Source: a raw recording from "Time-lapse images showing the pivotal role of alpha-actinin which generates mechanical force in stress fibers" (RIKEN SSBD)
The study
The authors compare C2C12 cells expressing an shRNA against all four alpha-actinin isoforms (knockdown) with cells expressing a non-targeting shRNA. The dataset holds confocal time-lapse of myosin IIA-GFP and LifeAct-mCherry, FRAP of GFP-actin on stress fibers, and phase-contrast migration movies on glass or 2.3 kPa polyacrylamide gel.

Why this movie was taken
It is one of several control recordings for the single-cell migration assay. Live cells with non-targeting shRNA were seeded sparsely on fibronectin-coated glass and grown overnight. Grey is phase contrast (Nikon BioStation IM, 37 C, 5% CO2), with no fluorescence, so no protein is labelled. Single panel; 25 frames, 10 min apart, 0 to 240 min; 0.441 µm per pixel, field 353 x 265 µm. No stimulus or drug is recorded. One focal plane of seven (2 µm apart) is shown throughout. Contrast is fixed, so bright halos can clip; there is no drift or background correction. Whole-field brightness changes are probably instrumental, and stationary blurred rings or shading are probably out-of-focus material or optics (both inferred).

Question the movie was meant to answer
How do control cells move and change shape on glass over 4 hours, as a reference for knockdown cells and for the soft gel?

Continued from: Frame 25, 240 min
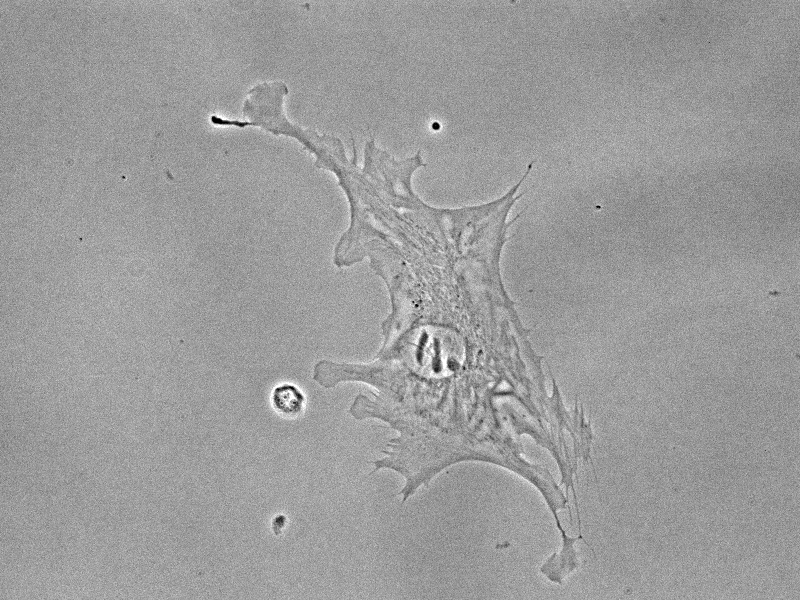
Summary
This C2C12 myoblast stays anchored at many sites and remodels the membrane between them. Actin assembly probably pushes out lamellae, integrin adhesions probably hold the tips, and myosin tension probably bends the edges inward; none of these is labelled. Lamellae repeatedly appear at process bases and spread outward, thinning the shaft behind them (long arm 20–40, 100–140, 150–170, 180–200 and 220–240 min; lower process 80–100 and 170–180 min). The round at 70 min failed. Tips often condense into dense bodies, and several sites refill along retained threads (50, 170 and 200–210 min). Other gains are lost: the serrated flank's fan, extended by 140 min, draws back about 18 µm by 170 min. The concave flank peels at 100 min, partly re-flattens by 120 min, pushes out a lobe at 220–230 min and withdraws it by 240 min. One tether thread disappears between 130 and 150 min, leaving a body behind. The nucleus drifts with reversals, turning mainly before 70 min and around 130–150 min, and moves about 12 µm in the last interval. No stable front forms by 240 min.

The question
On glass, this control cell remains well spread and multipolar for 4 hours, changing shape far more than it travels. Its nucleus ends roughly 25 µm from its start, after a winding path at least twice that long, while the long arm's tip finishes near its original place (0 and 240 min). Nuclear movement therefore does not equal whole-cell migration. Frames at 50, 140 and 210 min show shifting protrusions without a lasting leader. The movie answers the question partly: it describes one control cell, but cannot give a typical speed or persistence, or any effect of alpha-actinin loss or soft gel. Controls clearly vary: in another control recording, one cell polarises and moves its nucleus nearly 70 µm in 3 hours. Typical values need outline tracking across many cells and conditions.

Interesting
1. Outward-travelling lamellae recur on the long arm, at intervals of roughly 30–40 minutes late on, their edges advancing about 15 µm in 10 minutes when clearest. Neurite actin waves travel at about 2–3 µm/min (PMC5741660), so a similar wave is possible, but so are sheets assembled afresh. I am fairly sure of the recurrence, unsure of the mechanism. Faster LifeAct imaging with kymographs, with and without Arp2/3 inhibition, would help.

2. The nucleoli make roughly a quarter turn in one overall direction, and the nucleus crosses a largely anchored cell. Dynein or actin-coupled LINC forces could drive this. I am confident of the turn, not the cause. Nuclear and centrosome tracking during dynein inhibition or LINC disruption would separate them.

3. The process beside the long arm apparently leaves a fragment behind. Its tip fan condenses to a body on a thread by 30–50 min; the thread is still continuous at 130 min, a stub at 140 min and gone at 150 min. The body then rounds to about 3–4 µm and stays fixed to 240 min. Its rounding and arrest make separation likely, though a thread too thin to resolve is possible. It is slightly larger than typical migrasomes (about 0.5–3 µm, PMC11473597) and began as a collapsed tip, so it may instead be shed cytoplasm. Membrane dye, tetraspanin-4 imaging and photobleaching for continuity would test it.

